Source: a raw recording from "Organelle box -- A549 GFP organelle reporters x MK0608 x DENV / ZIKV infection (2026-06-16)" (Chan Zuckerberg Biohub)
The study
Live A549 human lung adenocarcinoma cells carrying one GFP organelle marker and one mCherry virus reporter per well are imaged with or without dengue or Zika virus, and with MK-0608, an inhibitor of viral genome replication, or its solvent DMSO.

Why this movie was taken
It is one of 16 fields of well D3 (dengue virus plus 30 µM MK-0608), part of a systematic collection with uninfected and DMSO wells for comparison; it was not chosen for what it shows. Top left: GFP-G3BP1, a stress-granule marker. Top right: label-free phase, one plane. Bottom left: mCherry reporter pAL40, a dengue infection sensor; from general knowledge, not the record, such sensors are anchored in the endoplasmic reticulum and move into the nucleus once cut by the viral protease. Bottom right: merge, GFP green, mCherry magenta. Only 4 frames, at 0, 6, 12 and 18 h after the first frame; filming began a few hours after virus was added, dose not given. Cells can move, divide or detach unseen between frames. 0.353 µm per pixel. Spinning-disk confocal; GFP is a maximum projection that may miss part of the cell depth. Gamma 0.7, fixed contrast, bright parts can saturate; no correction for bleaching, drift or focus.

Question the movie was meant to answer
In dengue-exposed cells given MK-0608, does the distribution or brightness of G3BP1 and of the sensor change over 18 h, and in which cells?

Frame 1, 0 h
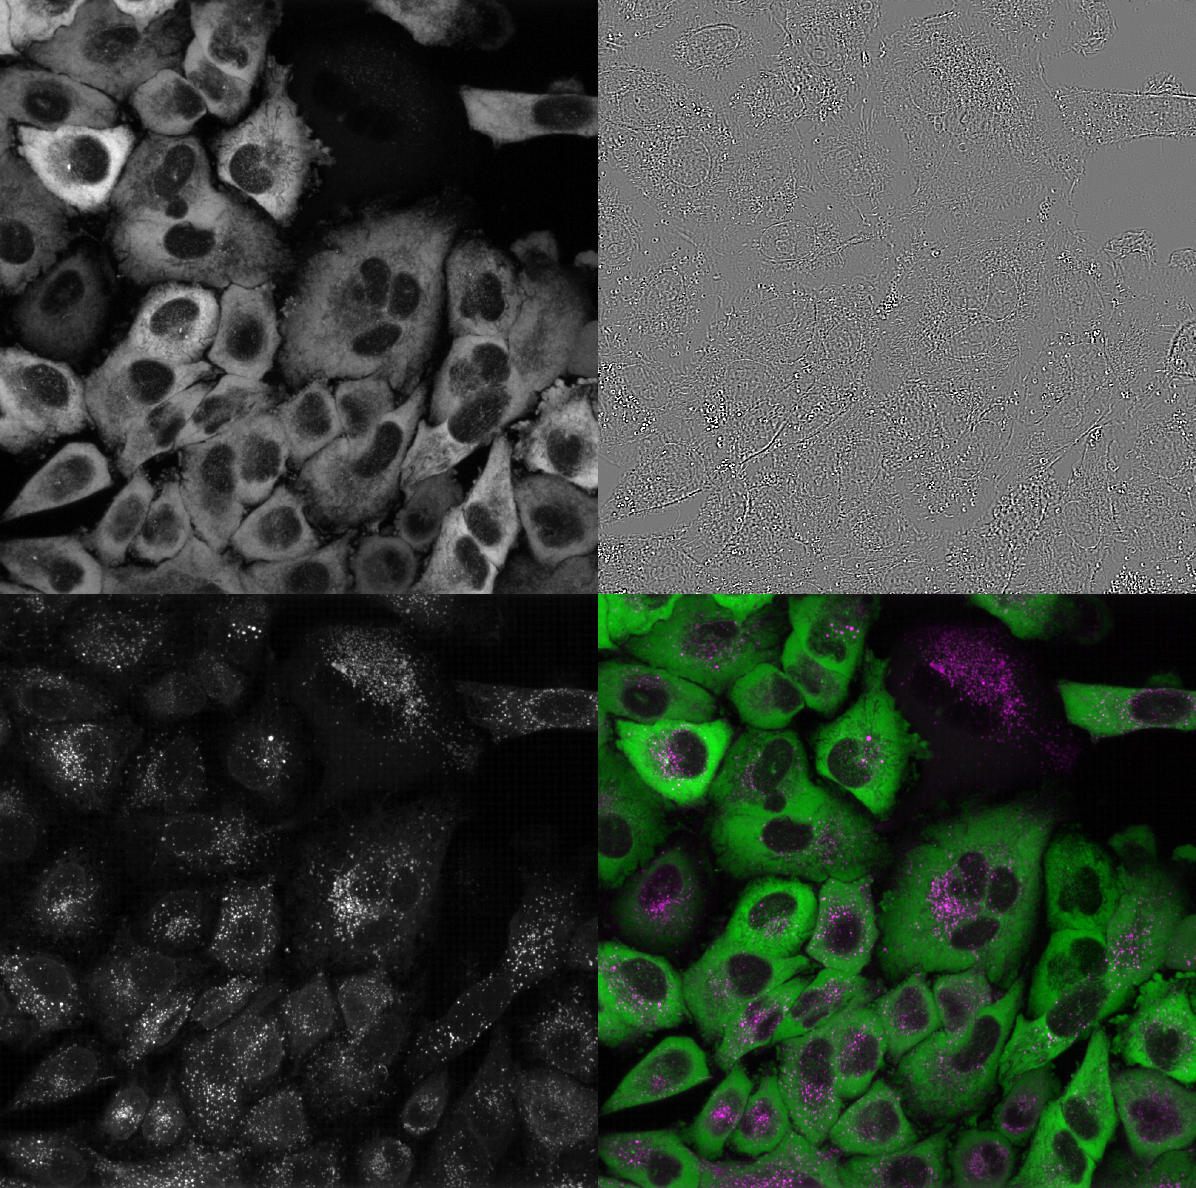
These A549 cells carry two readouts of dengue infection. G3BP1 is an RNA-binding protein that stays dispersed in the cytosol while translation runs; when initiation stalls, for instance after PKR senses double-stranded viral RNA, it condenses with idle mRNAs into stress granules, a response flaviviruses often suppress. The sensor should stay tethered to the ER until the viral NS2B-NS3 protease, made from translated viral RNA, frees its mCherry to enter the nucleus. MK-0608, a nucleoside analogue, blocks the viral polymerase but not entry or translation of incoming genomes, so the test is whether enough protease or RNA ever builds up to trip either readout.

For now neither is clearly tripped. G3BP1 fills the cytoplasm smoothly and is largely excluded from nuclei, without the multiple cytoplasmic granules of a stressed cell; isolated specks are too few to count as a response. Nuclei are no brighter for the sensor than in uninfected wells, apart from some haze in a small, rounded pair. Most sensor sits in perinuclear puncta rather than a clean ER network, probably because mCherry survives in lysosomes after turnover; uninfected cells have the same puncta, so they are not a sign of infection. Expression varies: one very large, spread cell has abundant sensor puncta but almost no G3BP1, and its multinucleate neighbour has both. This silence cannot distinguish uninfected cells from early or drug-blocked infection.

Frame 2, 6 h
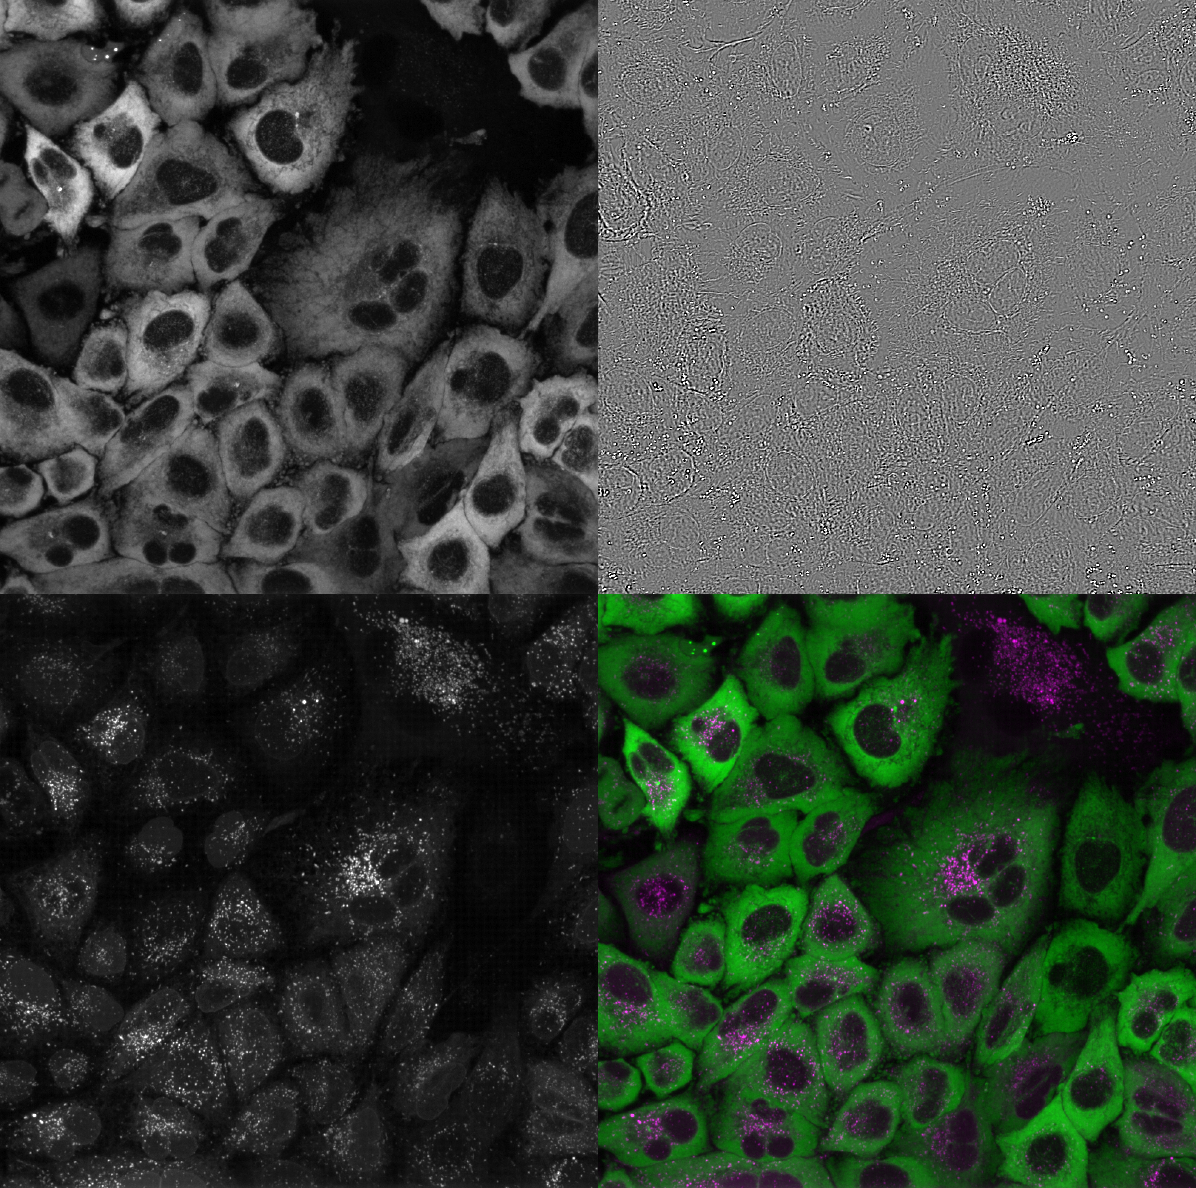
Hardly any sensor has been released yet: only 2 of 41 scoreable nuclei hold clearly more mCherry than the cytoplasm around them. Several cells do carry a faint, even haze over their nuclei, clearest in the two smaller cells beside the multinucleate giant. That is where freed sensor should go, so a little protease made from incoming genomes is one possible reading. Sensor entering nuclei as they reform after division is another. Typical nuclei stay at the level of uninfected wells, so the haze alone is not evidence of infection. The giant's nuclei stay dark, so any change is uneven between cells. In vehicle-treated dengue fields roughly a quarter of nuclei have already filled by now, which hints that MK-0608 delays the start.

G3BP1 remains dispersed almost everywhere, so there is no widespread translational arrest. A few bright G3BP1 spots sit in a small rounded lobe at one cell's margin and could be granules or an aggregate; one cell is not a response. The cells remain motile: they have rearranged, and the giant has spread from roughly 2,600 to 3,500 µm², pushing a ragged edge toward the huge sensor-rich cell, whose lack of G3BP1 makes that ground look empty.

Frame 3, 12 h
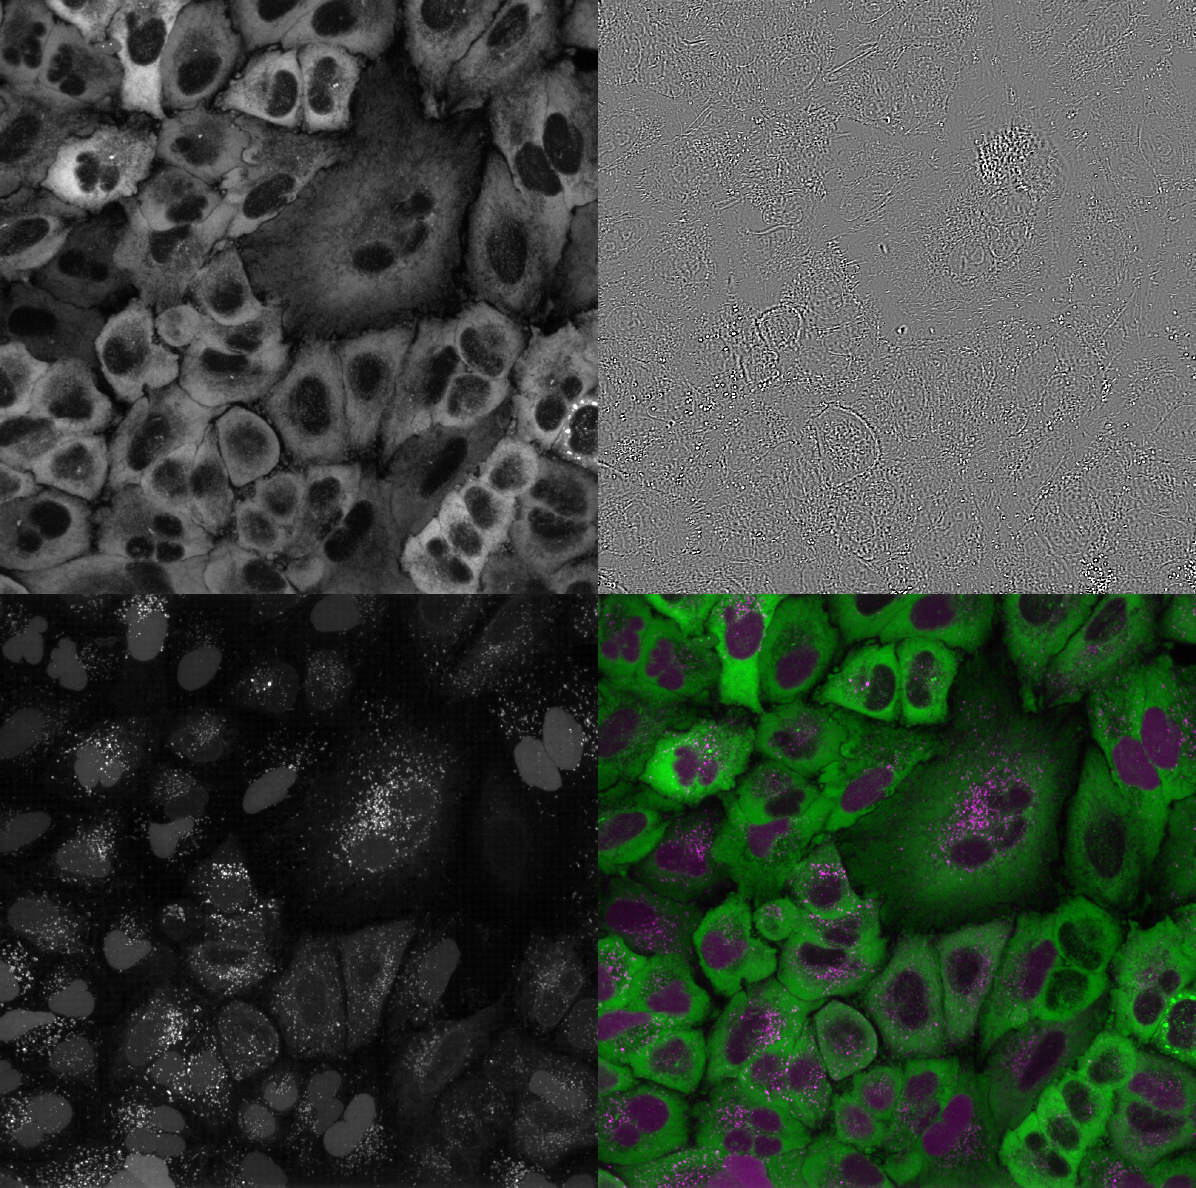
About half the cells have now released sensor into their nuclei (25 of 48 scoreable), so dengue protease has probably become active in them. Smooth mCherry fills these nuclei while the surrounding cytoplasm keeps mainly puncta, as expected if the ER pool has been cut. Uninfected wells, with drug or vehicle, show almost no filled nuclei at this time although their cells multiply too, so neither division nor background explains the change. A similar reporter began moving about 8 h after infection in other cells (PMC9640912). The giant is only starting: its nuclei have roughly doubled and now match its cytoplasm. Several cells below it still keep nuclei darker than their cytoplasm.

MK-0608 should leave translation of incoming genomes intact, so a small protease supply could accumulate cuts slowly; incomplete polymerase inhibition is equally possible. In two vehicle-treated dengue fields about 85% of nuclei have filled, so the drug may be slowing release. Unequal viral entry or sensor expression could explain the mosaic.

G3BP1 stays dispersed in nearly all sensor-positive cells. One cell at the field's edge forms many bright perinuclear foci, with sensor only slightly higher in its nucleus than its cytoplasm; such cells appear in vehicle dengue fields but not in the uninfected ones, so infection is a likely cause.

The huge G3BP1-poor cell has vanished and the giant has spread over its ground, to about 4,800 µm². The giant gained no nuclei, and its total G3BP1 signal changed little as it thinned, so loss of the neighbour is likelier than fusion.

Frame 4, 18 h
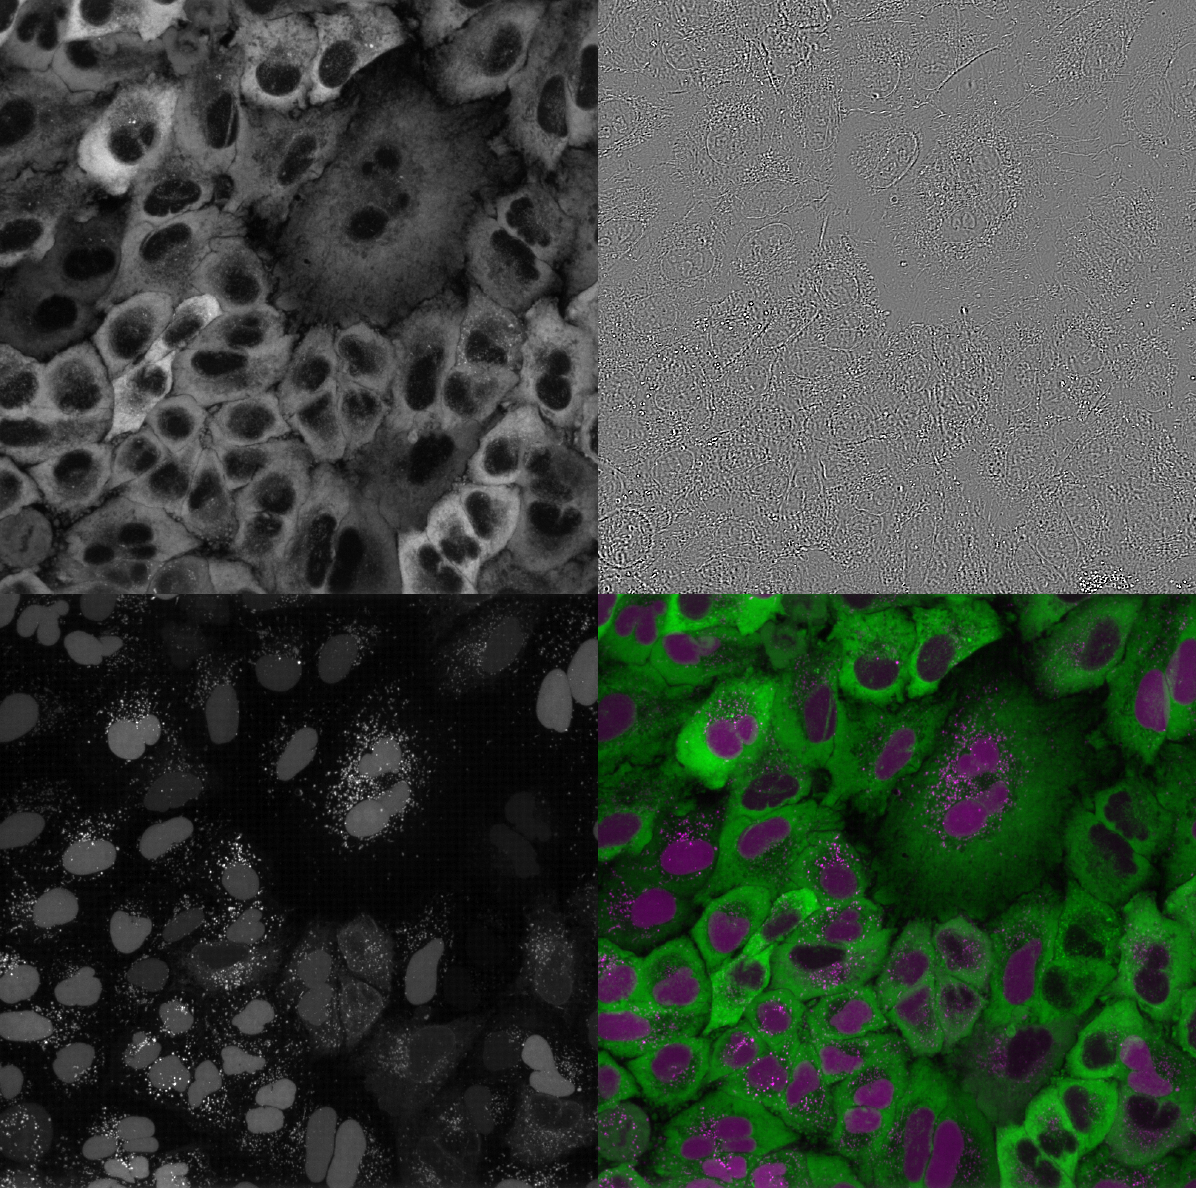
Sensor release has spread to cells that were lagging, most tellingly the giant. Its nuclei, only beginning to brighten at 12 h, are now three to four times brighter and its diffuse cytoplasmic sensor has drained away, with no sign that the cell divided, so nuclear reformation after mitosis is an unlikely explanation here. The bright G3BP1-expressing pair beside it also gains moderate nuclear signal. In all, 40 of 51 scoreable nuclei are positive. Viral protease seems to cross a threshold at different times in different cells, and the nuclei then retain the product.

Below the giant, two cells have apparently become four. Two neighbouring nuclei fill partly while the other two stay darker amid diffuse, ER-like sensor, suggesting incomplete cleavage; if these are sister pairs, sisters keep the same state. A pair with little sensor stays dark, so expression limits the readout.

G3BP1 remains dispersed even in strongly positive cells, including the giant; the one cell with fine specks has too little sensor to score. Vehicle-treated dengue fields now hold several cells with bright foci and uninfected fields none, so dengue can provoke granules here, and MK-0608 may reduce them by limiting double-stranded RNA. Dengue also suppresses granules in other cells (PMC5225315).

MK-0608 did not prevent sensor release. Uninfected nuclei stay almost all dark, so cleavage depends on virus; vehicle nuclei are brighter and nearly 90% positive, so the drug probably slows it, although each condition is a single well.

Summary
A549 cells hold the sensor outside the nucleus until dengue NS2B-NS3 protease cuts it loose, while G3BP1 reports whether stalled translation makes stress granules. At 0 h nuclei were no brighter for sensor than in uninfected wells, and G3BP1 was dispersed in the cytosol. At 6 h a few nuclei carried a faint, ambiguous haze. By 12 h about half the scoreable nuclei had filled, beside cells that stayed dark, and by 18 h about four in five, including those of a multinucleate giant that was only starting at 12 h and did not divide. Some cells with little sensor, or with sensor still around dark nuclei, had not switched. G3BP1 stayed dispersed in nearly all cells. Uninfected fields showed almost no release, so it depends on virus; vehicle-treated dengue fields switched sooner and more brightly. MK-0608 therefore seems to slow release without preventing it, through slow cutting by protease from incoming genomes, incomplete polymerase block, or both; its reported half-effective dose against flaviviruses is 5–15 µM (PMC4862633), not far below the 30 µM used. Cells went on spreading and apparently dividing, and one huge G3BP1-poor cell was lost between 6 and 12 h.

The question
The movie, with its controls, largely answers it. The sensor enters few nuclei by 6 h, about half by 12 h and most by 18 h, in small and multinucleate cells alike, with timing that differs between neighbours. At 12 h about 50% of nuclei were positive in each of two drug-treated fields, against about 85% in two vehicle fields and under 5% in two uninfected ones. G3BP1 distribution does not change consistently; foci appear in isolated cells at 6, 12 and 18 h. Cells with many bright foci were several per field in vehicle dengue fields at 18 h and absent from uninfected ones, and those with sensor often had filled nuclei, so foci are probably infection-linked and perhaps reduced by the drug. G3BP1 falls in the giant because it spreads from about 2,600 to 4,800 µm² with little change in its total; no general brightness trend is clear. Six-hour gaps could miss transient granules and prevent tracking of most cells. Each condition is a single well, so the slowing needs replicate wells.

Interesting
1. At 18 h strongly positive cells lose their diffuse cytoplasmic sensor yet keep puncta. The puncta, also present in uninfected cells, may be lysosomal mCherry that protease cannot reach. The pattern is clear, the identity is a guess; lysosomal dye and an uncleavable sensor would test it.

2. The giant's nuclei brighten together, slightly by 12 h and strongly by 18 h, whereas neighbouring small cells differ. A shared cytoplasm may make the whole cell, rather than each nucleus, the unit of switching. One giant gives low confidence; tracking multinucleate cells every 15–30 minutes, with staining for viral protein, would test it.

3. Lobed or multiple nuclei are common, from 0 h onward, and at 18 h many are sensor-positive. They also occur in uninfected fields, so infection is not needed; failed cytokinesis or the line's own variability are likelier. Confidence in their presence is high, in the cause low. Counting them across all wells, with a membrane marker to separate true multinucleation from overlap, would test it.

